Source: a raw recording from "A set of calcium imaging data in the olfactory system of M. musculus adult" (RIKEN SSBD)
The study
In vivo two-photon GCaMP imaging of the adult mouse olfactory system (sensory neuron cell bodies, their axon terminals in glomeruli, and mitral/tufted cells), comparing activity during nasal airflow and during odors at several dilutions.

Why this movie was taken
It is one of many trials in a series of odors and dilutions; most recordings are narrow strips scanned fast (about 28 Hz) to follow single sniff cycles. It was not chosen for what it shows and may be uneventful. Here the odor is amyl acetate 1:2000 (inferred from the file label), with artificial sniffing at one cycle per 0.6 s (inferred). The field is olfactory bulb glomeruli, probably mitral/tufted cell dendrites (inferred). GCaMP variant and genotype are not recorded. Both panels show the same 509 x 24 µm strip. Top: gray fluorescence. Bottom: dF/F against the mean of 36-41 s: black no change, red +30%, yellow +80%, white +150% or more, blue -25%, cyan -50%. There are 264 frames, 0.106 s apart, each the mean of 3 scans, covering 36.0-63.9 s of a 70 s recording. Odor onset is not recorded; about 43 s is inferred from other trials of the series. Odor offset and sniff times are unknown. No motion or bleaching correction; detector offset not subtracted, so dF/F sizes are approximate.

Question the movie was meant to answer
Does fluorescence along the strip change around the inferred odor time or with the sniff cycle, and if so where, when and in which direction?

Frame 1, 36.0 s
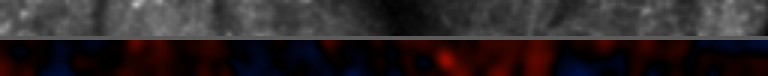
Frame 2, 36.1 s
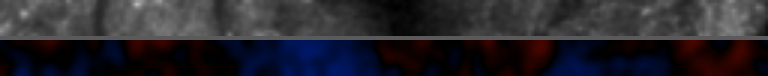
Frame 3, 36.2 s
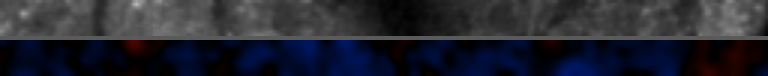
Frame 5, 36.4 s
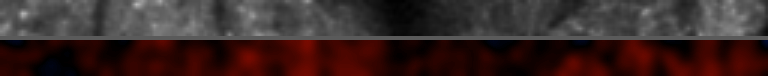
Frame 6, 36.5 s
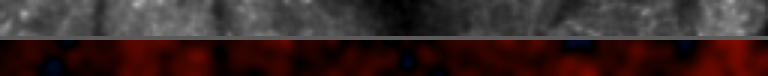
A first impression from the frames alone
Territory-wide slow fluctuation independent of sniff and odor, with abrupt reversals. Seen: high phases around 36.5, 39.1-39.7, 43.9-45.0, 48.0, 56.7, 59.4 and 63.6 s alternate with lows reaching about 20% below baseline (for example 51.9-52.7 and 58.3 s). Changes of 10-20% stop at the territory's own border, and transitions can take a few tenths of a second (raised to 39.7 s, slightly low at 39.9 s). Puncta keep their places. The pace looks similar before, during and after odor. Inference: coordinated up and down states of the mitral/tufted tufts of one glomerulus, for instance through dendritic coupling and intrinsic bursting, driven little by airflow. Mitral cell bistability is established from other work; a whole-glomerulus version in vivo, in a glomerulus that ignores the sniff, would be noteworthy. Local blood-volume or depth changes remain alternatives.

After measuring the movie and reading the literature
One smell-map unit flickers on its own schedule
In one recording from a mouse's olfactory bulb, one small territory brightened and dimmed as a unit at irregular intervals of seconds while its neighbours mainly followed the artificial sniffs, although it too carried a faint sniff rhythm and its longest bright period came just after the odor arrived.

Three tests that the claim needs cannot be run: repeat or blank trials, a calcium-independent channel, and vessel or breathing records. The finding rests on one territory in one trial.

A glomerulus gathers the input of one receptor type and passes it to a few mitral and tufted cells. Most of this strip rises at about 43.4 s, or pulses at 0.600 s with the artificial sniff. The last territory, beyond the dome, differs. It brightens and dims as a whole, with over 80% of its variance below 1 Hz in 3 of 3 epochs. Of 16 equal windows, only the two at that end are slow-dominated in every epoch. Its parts correlate at about 0.96 against noise near 0.017, and the modulation grows steeply across its border.

Could processing have made it? The baseline (36-41 s) contains bright phases, so 'below baseline' is relative and implies no suppression. Three-scan averaging would strongly reduce aliased heartbeat, though raw scans are unavailable. Shifts and blur change brightness by under 2%, with sharpness equal in bright and dim states. Display and excerpting cannot create contrast confined to one territory. Blood volume remains possible, as the modulation is nearly multiplicative.

Several measurements go against the first reading. The territory carries a faint sniff ripple in 3 of 3 segments, at consistent phase. Its largest step is at 43.7 s, just after odor onset, with p 0.02 after correction over 28 windows. Only 4 of 8 up events contain a fast rise, so 'abrupt' fits half. Two of 15 slow-correlation tests with other regions are positive, both with the dim region and of opposite sign, so independence is not complete. In late odor, responding glomeruli have comparable or larger slow variance. Bimodality is weak and there is no reliable period. Apparent switching at one sniff phase was a by-product of the ripple.

What is seen is a coherent, irregular fluctuation of one territory, mostly not sniff-locked. That it is neural is likely (about 70%) but inferred; cell type and mechanism are untested.

Ongoing fluctuations in active main-bulb glomeruli are reported in PMC13116878, and glomerulus-specific slow rhythms in the accessory bulb in PMC7244196. Bulb firing persists after nerve block (PMC3166066). What is left as new is the irregular, seconds-scale form beside sniff-driven neighbours, in one case. The source paper could not be read. I score it as a well-measured single case of a known kind.

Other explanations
Rough shares of probability, summing to about 100%.
1) Activity generated within the bulb (coupled mitral/external tufted cells), about 33%. For: bursting and population bursts known in slices (cited in PMC3166066). Against: slice external tufted bursts are near theta, faster than here; no direct evidence in this movie.
2) Graded sensory-axon drive (spontaneous firing, ambient odor, uneven flow), about 22%. For: common input gives a uniform territory; the weak sniff ripple and possible odor step show input reaches it. Against: many independent axons should average out (inference); in rat, nerve block left most spontaneous bulb firing unchanged. The label itself could be axonal.
3) Centrifugal or brain-state drive acting unevenly, about 15%. For: the late-odor correlation with the dim region. Against: 13 of 15 region-epoch tests are null.
4) Blood volume, vessel shadow or depth change, about 14%. For: multiplicative modulation (slope vs brightness r 0.87), no reference channel, some sharing with the dim region. Against: steps of 0.2-0.3 s, border at the gap, dome not co-varying, unchanged sharpness.
5) A weakly odor-responsive glomerulus whose other fluctuations are ordinary spontaneous noise, about 12%. For: step at 43.7 s (corrected p 0.02). Against: equal SD before and after odor.
6) Lateral motion, display, scatter or averaging, about 4%. Shifts of 1-2 px change brightness by under 2%; dome scatter has the wrong phase and scaling.

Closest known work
Nearest: PMC13116878 (opened in passages): main bulb of awake mice; about 8 Hz recordings show ongoing calcium fluctuations in active glomeruli (Figure S3, not seen), with functional unity of each glomerulus, sustained partly by airflow and cholinergic input. Same: ongoing whole-glomerulus calcium fluctuation in the main bulb. Differs: mixed label, awake, and the passages read do not compare fluctuations with sniff cycles.
PMC7244196 (opened in passages): accessory bulb, synchronous glomerulus-specific infra-slow periodic mitral rhythms. Here: main bulb, irregular, seconds.
PMC7378796 (opened in passages): 90.2% (anesthetized) and 64.6% (awake) of sensory-axon glomeruli sniff-lock by inhalation-triggered average, so weakly locked ones exist.
PMC3610170 (opened in passages): mitral/tufted fluctuations largely explained by sniffing and shared across the bulb; here mostly not shared.
PMC3166066 (opened in passages): spontaneous bulb firing persists with nerve block; a few units oscillate over minutes.
PMC8982644 (opened, only burst-mechanism text found). PMC6597857 (opened, nothing on this in passages read). PMC11275187 (not opened): mitral bursting in slices.
Left as new: only the irregular, seconds-scale fluctuation of 1 main-bulb territory beside 5 regions that carry a stronger or clearer sniff or odor signal.

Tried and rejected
Regular slow rhythm: AR1 p 0.33. Steps gated by sniff phase: rises p 0.04, falls p 0.004, but explained by a small constant sinusoid on random slow noise (p 0.82). Discrete two-state switching: weak, and shrinks without the onset burst. Motion, blur, saturation and leakage as main cause. Aliased heartbeat: not directly testable without raw scans; a 3-scan mean passes only 0.001 at 9.42 Hz and 0.04-0.11 at 9.1-8.5 Hz, so beats folding below 1 Hz would be strongly reduced if scans were contiguous. Complete independence from all other regions: not upheld, 2 of 15 tests positive.

